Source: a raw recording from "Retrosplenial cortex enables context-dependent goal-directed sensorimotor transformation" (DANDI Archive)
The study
Thirsty head-fixed mice lick for water within 1 s of a 3 ms whisker deflection, rewarded only under one of two background noises; licking after a 10 ms tone is always rewarded. The authors ask how context changes cortical activity from sensation to movement.

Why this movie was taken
One of many sessions combining imaging with a blue laser aimed at one cortical site per trial, to excite inhibitory neurons (VGAT-ChR2; line inferred). Mouse PB187, awake; left dorsal cortex, widefield through cleared skull. jRGECO1a: brighter means more population calcium; single cells unresolved. One dF/F panel, black -2.1%, white +8.1%; anterior right, lateral up, midline at bottom, top right outside brain. Pixels 27.8 µm. Four 5 s trials are joined, so the picture jumps every 5 s; 0.1 s per frame (5 raw averaged), smoothed, each pixel's 25th percentile subtracted. Pink noise (whisker rewarded). Whisker at 1.0 and 6.0 s, tone at 11.0 and 16.0 s; first licks ~1.4, 6.6, 11.4, 16.4 s, all watered. Laser lasts 1 s from each stimulus: off-brain control site just off the left edge (first, fourth), x 27%, y 31% (second), x 49%, y 60% (third). No haemodynamic or motion correction; blood volume alters brightness, and a bright laser spot is artefact.

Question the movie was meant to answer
Where and when does cortical signal change around stimulus, licking and laser, and does it differ between trials?

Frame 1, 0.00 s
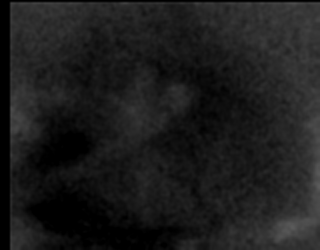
The dorsal cortex is between stimuli, one second before the whisker is deflected, and its population calcium is low and uneven. Most of the sheet lies near its baseline. Two posterior patches, one of them close to the midline where visual and retrosplenial cortex probably lie, sit near or below the bottom of the range, while central, probably somatosensory, cortex and a small anterior-medial frontal patch are slightly higher. In other awake mice, such patterns reflect ongoing activity tied to arousal and small movements, but blood volume near the midline vessels could also darken tissue here.

The reporter, jRGECO1a, brightens when calcium enters spiking neurons, so each pixel pools many cells and their processes. A whisker deflection normally reaches barrel cortex through brainstem and thalamus within tens of milliseconds, then secondary somatosensory and whisker motor cortex. If the mouse chooses to lick, frontal and tongue-jaw motor areas join in, and activity often becomes widespread. Pink noise tells this mouse that the whisker pays.

The experiment will probe that route by using blue light to drive ChR2-expressing inhibitory neurons, which release GABA onto nearby pyramidal cells and should silence one site, compared with off-brain light. No stimulus or laser response is present yet.

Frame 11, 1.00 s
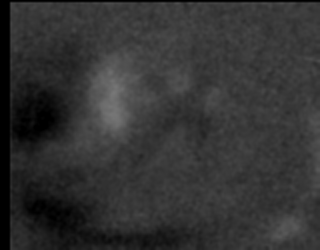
Before the whisker moves, the cortex shifts into a more active state. Calcium rises modestly across most of the sheet between about 0.6 and 0.8 s, while local patches in central, probably somatosensory, cortex brighten and fade within a few tenths of a second. No stimulus drives these, so arousal or a small movement is a likely cause. The larger posterior dark patch also fades by about 0.3 s, faster than blood volume usually changes, whereas the dark midline strip persists and could still be vascular.

At 1.00 s an elongated patch at the mapped position of whisker barrel cortex brightens by about 2% in one bin, a bigger local jump than any before the stimulus. Its place and timing fit the first thalamus-driven whisker response, like the focal somatosensory activation seen in other mice (PMC8285666), though one trial cannot exclude spontaneous activity. Posterior cortex near the control laser falls by about 1% in the same bin. In this mouse's stimulus-free, lick-free trials control light does the same, whereas a mouse probably lacking ChR2 shows no such fall, so stray light recruiting inhibition is the likeliest cause. Frontal cortex shows no clear lick-related rise.

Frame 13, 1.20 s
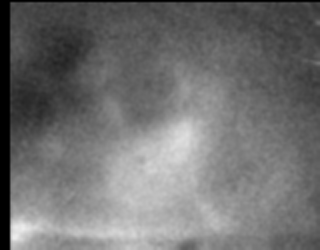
The probable whisker response is now joined by a much broader activation, 0.2 s before the first lick. By 1.10 s calcium rises together across medial and central cortex. By 1.20 s it is strong in a central focus, probably medial somatosensory or adjoining motor cortex, at roughly 6% above baseline. The putative barrel patch holds near 3%, so its neighbours overtake it, while posterolateral cortex stays low.

Frontal cortex rises more weakly, so this looks less like a tongue-motor command alone than whisking, body movement and arousal recruiting many areas as the mouse reacts. Corticocortical and thalamic input probably spreads it, but 0.1 s bins cannot resolve a route. The control laser clearly does not block it.

The midline strip flips from dark to bright, reaching about 7% at its posterior end, probably in retrosplenial cortex. That is too fast for blood volume alone, weakening my vascular reading, though brain motion could contribute to its thin edge.

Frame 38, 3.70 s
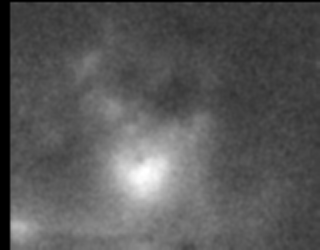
The cortex moves from broad reaction-related activity to what looks like drinking, then to body-related activity. By 1.60 s, after the first lick, the central band persists and calcium rises in a separate anterolateral patch. That patch dominates at 2.00 and 2.40 s, weakens by 2.90 s and is mostly gone by 3.30 s. Its position and timing fit orofacial somatosensory cortex, driven by tongue, lip and water contact, while frontal cortex rises only modestly, so feedback from licking probably outweighs motor command here.

The medial somatosensory band falls by 2.00 s and rebuilds from 2.90 s, then narrows by 3.70 s to a posteromedial focus near the top of the range, probably hindlimb or trunk cortex. No stimulus accompanies this, so a posture shift or stepping is likely. Probable retrosplenial activity outlasts the laser.

Posterolateral cortex beside the control light is darkest at 1.60–2.00 s, then lifts by about 1% within 0.1 s of laser offset and more by 2.20 s. In laser-free trials this mouse's posterior cortex rose rather than fell as it reacted and began to lick. Stray-light inhibition therefore fits better than lick-related suppression, and blood volume would hardly follow the light so closely.

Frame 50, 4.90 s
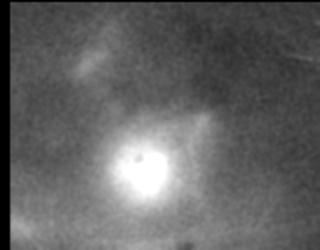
The cortex settles into sustained, body-related activity long after the whisker cue and laser have ended. The posteromedial focus, probably hindlimb or trunk cortex, strengthens past the top of the range by 3.90 s. It becomes broader and less peaked at 4.30–4.70 s, then exceeds the range again at 4.90 s. This waxing and waning in one place fits repeated limb or posture movements feeding back through thalamus, supporting my earlier reading, although no body video confirms it.

A smaller anterolateral patch, plausibly forelimb cortex, brightens most clearly at 4.50 s while the main focus is below its peak, so the two are not simply rising and falling together. Thin lines near this patch look like vessel edges exposed by brain motion or blood-volume change, but neither easily explains the large focus.

A posterolateral patch, between mapped secondary somatosensory and auditory cortex, stays modestly active. It is not the probable barrel patch that answered the whisker, which has dipped to about 1% by 4.40 s. Probable retrosplenial cortex still fluctuates, so its activity continues. Apart from a sheet-wide lift near 4.70–4.80 s, frontal cortex stays fairly low.

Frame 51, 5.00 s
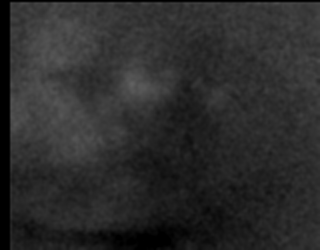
The cortex is now in a different, quieter moment: a second trial begins here, one second before its whisker deflection. The posteromedial focus, probably hindlimb or trunk cortex, sits near baseline, but the join hides how and when its activity ended, so this is not a 0.1 s shutdown.

Most of the sheet lies near baseline, with population calcium only slightly raised in a central, probably somatosensory, patch and in broad posterior and posterolateral cortex. With no stimulus or laser yet, this is probably ongoing activity linked to arousal or small movements. Frontal cortex shows no focal rise.

The probable retrosplenial strip is again below baseline, as before the first whisker. That recurrence fits an area quiet at rest and recruited when the mouse reacts, though slow vascular differences remain possible.

This trial's laser will target posterolateral cortex, between mapped secondary somatosensory and auditory areas and roughly 1.5 mm from the probable barrel patch. That site is now relatively quiet, so silencing may show mainly as a missing whisker response rather than a drop.

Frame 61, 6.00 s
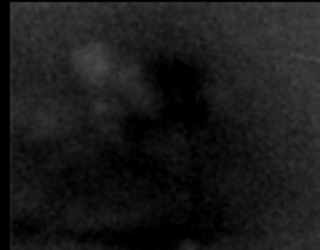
The cortex first builds another spontaneous burst, then drops as the laser starts. From 5.50 to 5.80 s, calcium climbs in central somatosensory cortex and more weakly in a posterior patch, again without a stimulus, so whisking, movement or arousal is likely. By 6.00 s both have largely faded. In that one bin calcium falls by more than 0.5% over about 60% of the sheet, strongly in posterior cortex and in a zone anterior to the target, and least far anteriorly.

Laser-driven interneurons are the likeliest cause, silencing pyramidal cells and removing their excitation of connected areas. In other VGAT-ChR2 mice inhibition starts within about 10 ms and spreads 1 mm or more beyond the light (PMC6892606). Stimulus-free laser trials in another mouse of this study fell similarly, while a mouse probably lacking ChR2 did not. A spontaneous downswing may add to it. In the first trial only posterior cortex fell.

The small focus remaining near the target cannot be read as a sensory response, because laser light falls there. Probable barrel cortex, outside the spot, drops by about 1% where it rose by about 2% in the first trial, so its whisker response is missing here, while the drop itself shows that my expectation was too narrow.

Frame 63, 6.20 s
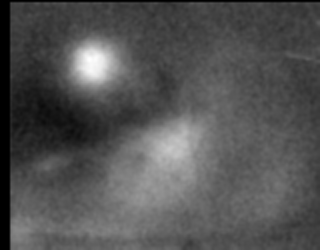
The cortex now launches a broad reaction to the second whisker stimulus even though the laser is aimed at posterolateral cortex, near secondary somatosensory and auditory areas. By 6.10 s calcium climbs in a band from central somatosensory cortex to the midline, and by 6.20 s it is strongest in the same central region as in the first trial, 0.4 s before the first lick. Probable retrosplenial cortex again flips from low to raised, and anterior-medial frontal cortex rises weakly. Inhibition at the target therefore does not abolish this widespread response, which other pathways or early movement and arousal could drive, although the sheet-wide rise is about a third smaller than in the first trial at this delay.

The zone anterior to the target and probable barrel cortex regain only about their pre-laser level, where barrel cortex stood 2–3% above it in the first trial. The reaction probably pushes against continuing inhibition there.

Cortex just posteromedial to the target falls further, and spreading inhibition is the likeliest cause. The intense spot is laser artefact, because blue light brightens jRGECO1a without calcium (PMC4846379), and it hides local silencing.

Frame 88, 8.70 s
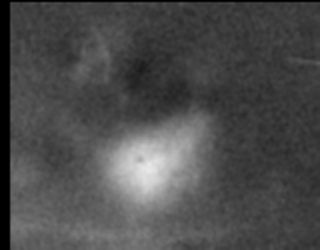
The cortex again passes from reaction to drinking to body-related activity, despite the laser on the lateral target. From the first lick, about 6.6 s, calcium rises in the probable orofacial patch and more weakly in an arc into frontal cortex, while probable retrosplenial cortex brightens. The orofacial patch outlasts the laser at 7.40 s and fades by 7.90 s, as expected if licking and water contact drive it. The central focus peaks near 6.40 s, sags below 4% by 6.90 s and regains over 5% just after the laser ends, then activity favours probable hindlimb or trunk cortex, reaching about 7% by 8.70 s. The first trial did this at the same delay, supporting a repeated post-drinking movement.

Around the target, the drop deepens to the bottom of the range by 6.90 s, then its posterior part lifts by about 1.5% within 0.1 s of laser offset. Such light-locked release supports spreading inhibition over lick-related suppression. Cortex just anterior also lifts above baseline by 7.20 s but darkens again from 7.50 s with the laser off, so blood volume or surround inhibition fits that second low better than lasting laser suppression. The bright spot decays over about 0.5 s after the light, as in a mouse probably lacking ChR2, supporting artefact.

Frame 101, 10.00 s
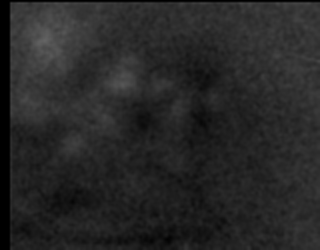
The second trial ends with the cortex leaving its body-related state, unlike the first, where this activity lasted to the join. The probable hindlimb or trunk focus weakens after 8.90 s, is faint by 9.40 s and essentially gone by 9.60 s. Such a decline fits spiking stopping and jRGECO1a's calcium signal decaying, probably because the movement ended.

Activity then becomes patchy. An area beside probable retrosplenial cortex dips by 9.70–9.80 s while a posterior neighbour brightens, and by 9.90 s central cortex falls by more than 1% in one bin, with no laser to explain any of this. A posterior dip alone is therefore weak evidence for inhibition unless it follows the light's timing. Cortex just anterior to the lateral target recovers by 9.10 s, and small patches there brighten later, so its low was temporary.

At 10.00 s, across the join, the third trial starts quiet, with probable retrosplenial cortex low for the third time. Its laser will target the anterior part of the body-related focus, near the central reaction region, testing whether that response to a tone needs this site.

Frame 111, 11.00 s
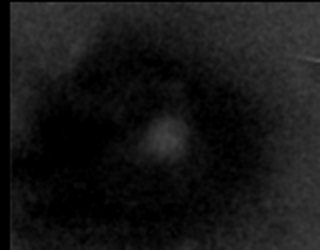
The cortex drifts through another spontaneous active phase, then collapses around the laser target as the tone starts. From 10.20 to 10.70 s, calcium waxes and wanes in central, probably somatosensory, patches, then rises in posterior cortex and, by 10.80 s, beside the midline, probably retrosplenial, as the central patches fade. Small movements or arousal could drive this.

By 11.00 s a broad zone surrounding the target falls toward or below the bottom of the range, deepest posteriorly, while far anterior and posterolateral cortex stay nearer baseline. Interneurons releasing GABA probably silence pyramidal cells here and withdraw excitation from connected areas. The fall looks too fast for blood volume, covers about 80% of the sheet in one bin and exceeds any spontaneous fall so far. Stimulus-free laser trials in another mouse of this study fell too, but a mouse probably lacking ChR2 did not, so an optical effect or a chance downswing is a weaker explanation. The target's glow is laser artefact.

A smaller onset drop accompanied the lateral laser, while the control light lowered only posterior cortex. No tone or lick response is visible yet; auditory cortex probably lies mostly lateral to this view.

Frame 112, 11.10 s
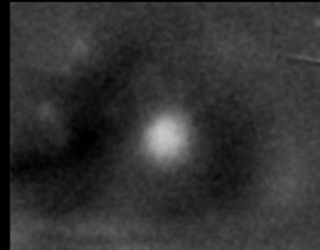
The cortex begins to recover and reorganise 0.1 s after the tone, still about 0.3 s before the first lick. Calcium returns toward baseline over much of the collapsed zone and rises slightly, by roughly 1%, along the midline in probable retrosplenial cortex, in anterior-medial frontal cortex and in two small posterior foci. Sound-driven arousal or preparation to move could recruit these areas, and the posterior foci could also reflect visual cortex responding to laser light or ongoing activity.

Low activity persists in a posterior arc and just anterior to the target, where interneuron-driven silencing and lost local excitation probably hold it down. Much of the drop reverses with the laser on, yet in stimulus-free laser trials of another mouse in this study the low lasted through most of the light. The tone-driven reaction therefore probably pushes against continuing inhibition, rather than the inhibition having ended.

After both whisker stimuli a central-to-midline band was already climbing by now. Here it is weak, but tone, silencing and the artefact covering the target cannot be separated.

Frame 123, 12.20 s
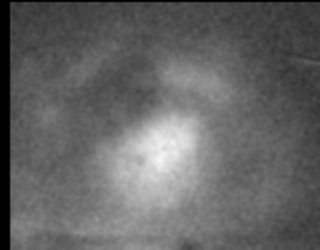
The cortex around the target escapes suppression once the laser ends, and activity surges there. By 12.20 s, within 0.2 s of offset, a broad focus extends posteromedially from the target, near the top of the range. Its hindlimb or trunk part climbs from below 1% to about 5%, well outside the laser spot, so lingering artefact alone cannot explain it. Pyramidal cells may rebound as GABA release stops, as recorded in other VGAT-ChR2 mice (PMC6892606). In stimulus-free laser trials from this study, however, tissue returned only to baseline or slightly above it, while a licking trial in another mouse did lift strongly. Reaction- or body-related input unmasked at offset is therefore at least as likely.

During the laser, probable retrosplenial cortex rises strongly by 11.30 s, just before the first lick, then fades, and an arc into frontal cortex brightens modestly. The reaction and licking therefore survive, but tissue flanking the target does not join in. Zones posterolateral, including probable barrel cortex, and anteromedial to it stay low until about 12.00 s and lift together by 12.10–12.20 s, so inhibition there appears to last as long as the light. The probable orofacial patch, weak during licking, sharpens after offset.

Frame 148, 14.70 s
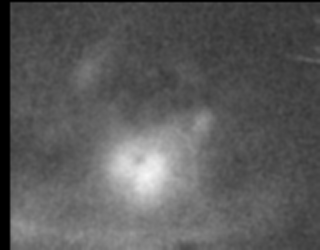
The cortex passes from the post-laser surge into the same body-related state that followed both earlier rewards. The surge over the target fades by 12.60 s, partly because the laser's afterglow decays there, so its brevity cannot prove a rebound. Probable barrel cortex flares to about 4% at 12.50 s, perhaps with whisking now that its suppression has lifted. Calcium then builds posteromedially into a compact focus, probably hindlimb or trunk cortex, by 13.00–13.90 s. It began about 2 s after the first cue too, so this later phase needs no lasting laser effect. After broadening at 14.30 s, it sharpens as a small, probably forelimb, patch emerges by 14.70 s, fitting limb or posture movement.

The probable orofacial patch is gone by 12.70 s. The adjoining lateral zone darkens below baseline, deepest at 13.40–13.90 s, and recovers by 14.70 s. This slow dip, 2–3 s after the cue with the laser off, fits blood flowing into recently active tissue and absorbing light, though surround inhibition is possible. The second trial's later low had similar timing, making lasting laser suppression less likely there. Bright vessel outlines fit vascular change or motion.

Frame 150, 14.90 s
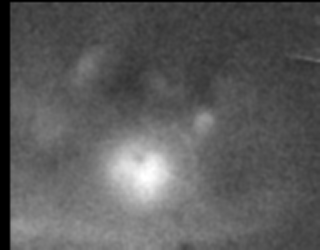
The cortex concentrates its late body-related activity instead of spreading it. Calcium in the probable hindlimb or trunk focus climbs to the top of the range by 14.80 s and stays there, while the tissue linking it to the probable forelimb patch dims by 14.90 s, leaving that patch small and round. Separate peaks fit feedback from different body parts during one movement, probably sharpened by local inhibition, but no body video confirms this.

The adjoining lateral zone darkens again by roughly 1% over 0.2 s, in two areas flanking a faint patch. That is fast for blood flow alone, so surround inhibition or reduced excitation now deserves more weight than I gave it at 14.70 s, although brain motion could add to it.

The focus is still strong 3.9 s after the cue, as in the off-brain trial, whereas it faded in the lateral-laser trial. Its duration probably follows the mouse's movement, but three trials cannot exclude a laser effect.

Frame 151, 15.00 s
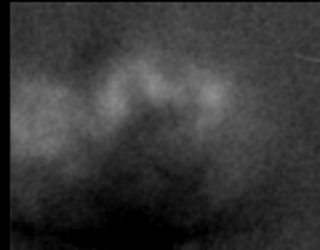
The cortex is now in another moment: the fourth trial begins one second before its tone, so the join, not a 0.1 s shutdown, removes the probable hindlimb or trunk focus.

Unlike the earlier quiet starts, this one splits clearly into active lateral and quiet medial cortex. Calcium is raised by roughly 2–3% in an arc of lateral patches, probably whisker and neighbouring face or forelimb somatosensory cortex, and in a broad posterior patch, probably visual. No stimulus or laser drives them, so whisking or changing arousal is plausible. Probable retrosplenial cortex starts low for the fourth time, but now the low spreads into medial cortex and falls below the range. Reduced firing there fits my resting-state reading, although greater blood volume near midline vessels could add to it.

This tone will come with off-brain light. If the broad drop seen at the third trial's onset does not recur, cortical silencing becomes its likelier cause.

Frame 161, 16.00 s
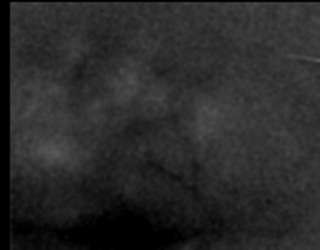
The cortex moves through more spontaneous activity before the tone, with the lateral and posterior areas behaving separately. By 15.20 s most of the arc in probable whisker and face or forelimb cortex has collapsed. Small patches persist or re-form there until 15.50 s, when calcium peaks more centrally, then fade. The broad posterior patch, probably visual cortex, stays active and strengthens by 15.80 s, so arousal or movement is not driving all areas equally. Probable retrosplenial cortex partly recovers from 15.30 s, then falls again by 16.00 s.

At tone and laser onset the posterior patch loses nearly 2% and shrinks to a small focus. It lies near the control laser, and posterior cortex also darkened at light onset in the first off-brain trial and in this mouse's stimulus-free control trials, so stray-light inhibition is the likeliest cause. Central cortex stays near baseline, without the third trial's broad collapse, which favours cortical silencing there. But the laser-free loss of the arc within 0.2 s shows that abruptness alone is not evidence of a light effect; repetition at light onset is. No tone response is visible yet.

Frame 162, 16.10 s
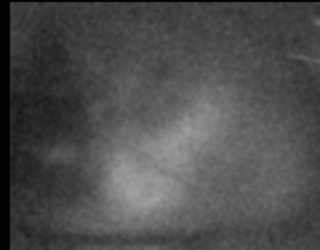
The cortex launches a broad reaction within about 0.1 s of the tone, 0.3 s before the first lick. Calcium rises by several percent in a diagonal band from central, probably somatosensory or adjoining motor, cortex to a posteromedial area bordering probable retrosplenial cortex, which flips from below the range to above baseline. Frontal cortex rises more weakly. A similar band followed both whisker stimuli, so it is not whisker-specific and more likely reflects arousal and early body movement; the possible barrel patch does not stand out, as it did after the first whisker deflection.

The band crosses the site silenced in the third trial, where the same tone raised the midline only about 1% by this time. This favours interneuron-driven silencing as the cause of that weak response, though with one trial each, behavioural state could also differ.

Posterolateral cortex instead falls by about 0.5–1% and the posterior focus dims. In laser-free lick trials of this mouse posterior cortex rises with the reaction, so stray control light recruiting inhibition explains this better than a reaction-related drop.

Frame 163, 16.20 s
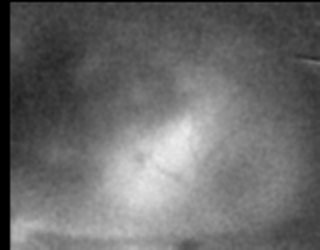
The cortex amplifies its reaction to the tone, still 0.2 s before the first lick. In 0.1 s, calcium in the central-to-posteromedial band climbs by roughly 3% to near 7%, and its strongest part moves from the posteromedial end to central, probably somatosensory or adjoining motor, cortex. The first whisker response peaked there at the same delay, which strengthens a shared arousal and early-movement response, probably driven by thalamic and corticocortical input. The peak borders the third trial's laser target, so the response silencing may have weakened there is now clearer.

Probable retrosplenial cortex also rises along the midline, brightest posteriorly as in the first trial, though thin shifting vessel edges show that motion may contribute. Frontal cortex brightens more modestly and diffusely, consistent with lick preparation but not specific to it.

Posterolateral cortex stays low, but tissue between it and the midline recovers with the control laser still on. Stray-light inhibition is therefore probably limited to cortex nearest the light, or outweighed by the reaction further medially.

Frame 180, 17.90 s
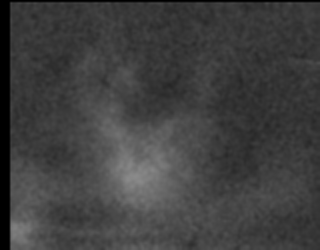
The cortex passes from tone reaction to licking, then back toward body-related activity. At 16.50 s, just after the first lick, calcium saturates at the band's anterolateral end, near mapped tongue and jaw cortex, and the arc into frontal cortex strengthens. By 16.80–17.00 s the lead passes to an adjacent lateral patch, probably orofacial cortex fed by tongue and water contact, while the band and frontal arc weaken. That patch fades by 17.60 s, sooner than in the first trial, possibly because licking ended earlier.

The posteromedial focus starts rebuilding at 17.10 s, as the control laser ends, and weakens by 17.90 s. The third trial's surge had similar place and timing, so a rebound there remains insecure, although that surge was stronger.  A faint posterior limb toward possible barrel cortex may reflect whisking.

Posterolateral cortex is lowest near 16.50 s and creeps up while the laser is on, then lifts by almost 1% at 17.10 s as the light ends, as in the first off-brain trial. That favours stray-light inhibition over lick-related suppression or blood volume. Probable retrosplenial activity peaks at 16.30 s along most of the strip and near 16.70 s posteriorly, where alone it survives.

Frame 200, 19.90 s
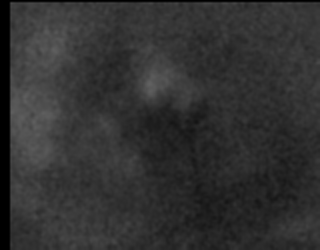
The cortex leaves its body-related state and returns to laser-free, patchy activity like that before the tone. The probable hindlimb or trunk focus weakens by 18.20 s and is gone by 18.60 s, along with most posterior retrosplenial activity. It lasted to the join in the first off-brain trial, so its duration varies without cortical laser, supporting a link to movement.

Calcium then builds in lateral somatosensory patches, probably face or whisker, peaking near 19.60 s and weakening by 19.90 s, as medial cortex falls, touching the bottom of the range only briefly near 19.70 s. This lateral-active, medial-quiet split resembles the trial's start; whisking or falling arousal could drive it.

Posterior, probably visual, cortex swings most. A dip appears at 18.60 s, is deepest near the midline at 18.90 s, and returns laterally at 19.20 s; much of that tissue is raised by 19.60 s. A reversal within 0.4 s suggests pyramidal populations pausing then firing together, not blood volume. Such laser-free dips mean that one posterior dip proves nothing, but unlike those under the control laser they do not start and stop with the light.

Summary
Dorsal cortex turns a cue into behaviour through linked areas, with jRGECO1a reporting their pooled calcium. Before each cue, cortex is quiet or patchily active without any stimulus, probably with arousal or small movements. The first whisker deflection is followed at once by a rise at the mapped barrel cortex (1.00 s). About 0.1–0.2 s after whisker (1.20, 6.20 s) or control-trial tone (16.10–16.20 s), and before the first lick, calcium rises in a band from central, probably somatosensory or motor, cortex to the midline, where probable retrosplenial cortex flips from low to raised. Frontal cortex rises more weakly. During licking, activity moves to a probable orofacial patch (2.00–2.40, 6.60–7.40, 16.80–17.00 s), probably driven by tongue and water contact. A posteromedial, probably hindlimb or trunk, focus follows in every trial (3.70–4.90, 8.70, 13.00–14.90, 17.30–17.90 s), probably with body movement. Blue light should make interneurons release GABA onto pyramidal cells. With both cortical targets lit, calcium fell across much of the sheet within 0.1 s (6.00, 11.00 s); the reaction then partly refilled it, and nearby tissue lifted when the light ended (7.10, 12.10–12.20 s).

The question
The movie answers partly. It shows when and where signal changes: a central-to-midline rise before licking (1.20, 6.20, 16.20 s), orofacial activity during it, and posteromedial activity later. Trials do differ. The lateral laser left a broad but smaller reaction, with no clear barrel response at whisker onset (6.00 s against 1.00 s) and a low around its target (6.80–7.00 s). The central laser accompanied a weak early tone response (11.10 s against 16.10 s), flanking lows lasting as long as the light, and an offset surge (12.20 s). The off-brain control light was not inert: posterior cortex beside it fell at onset and lifted within 0.1–0.2 s of offset (1.00, 2.10, 16.00, 17.10 s). The same happened in this mouse without stimulus or licking but not in a mouse probably lacking ChR2, so stray-light inhibition is the best explanation. Licking occurred in all four trials. With one trial per cue and laser combination, only pink noise, and spot artefact hiding each target, the size of silencing and context effects cannot be established.

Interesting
1. Probable retrosplenial cortex starts low in all four trials (0.00, 5.00, 10.00, 15.00 s) and rises around each reaction. It may follow arousal or engagement. The pattern is fairly clear, its cause is not; low blood-corrected signal before many cues, compared with pupil and face video, would test it.

2. A posteromedial focus returns about 2–3 s after most cues but lasts differently, even between off-brain trials (4.90 against 18.60 s). Repeated post-drinking limb or posture movement is a moderately confident guess. Limb tracking, unrewarded trials and mapping by limb touch would test it.

3. Cortex around the third trial's target surges within 0.2 s of laser offset (12.20 s), as rebound firing or as reaction input no longer held down. Confidence in rebound is low, because weaker activity returned there after off-brain light (17.10–17.30 s) and stimulus-free laser trials show little overshoot. Electrode recordings, ramped light offset and opsin-negative mice would separate rebound, unmasking, movement and artefact.

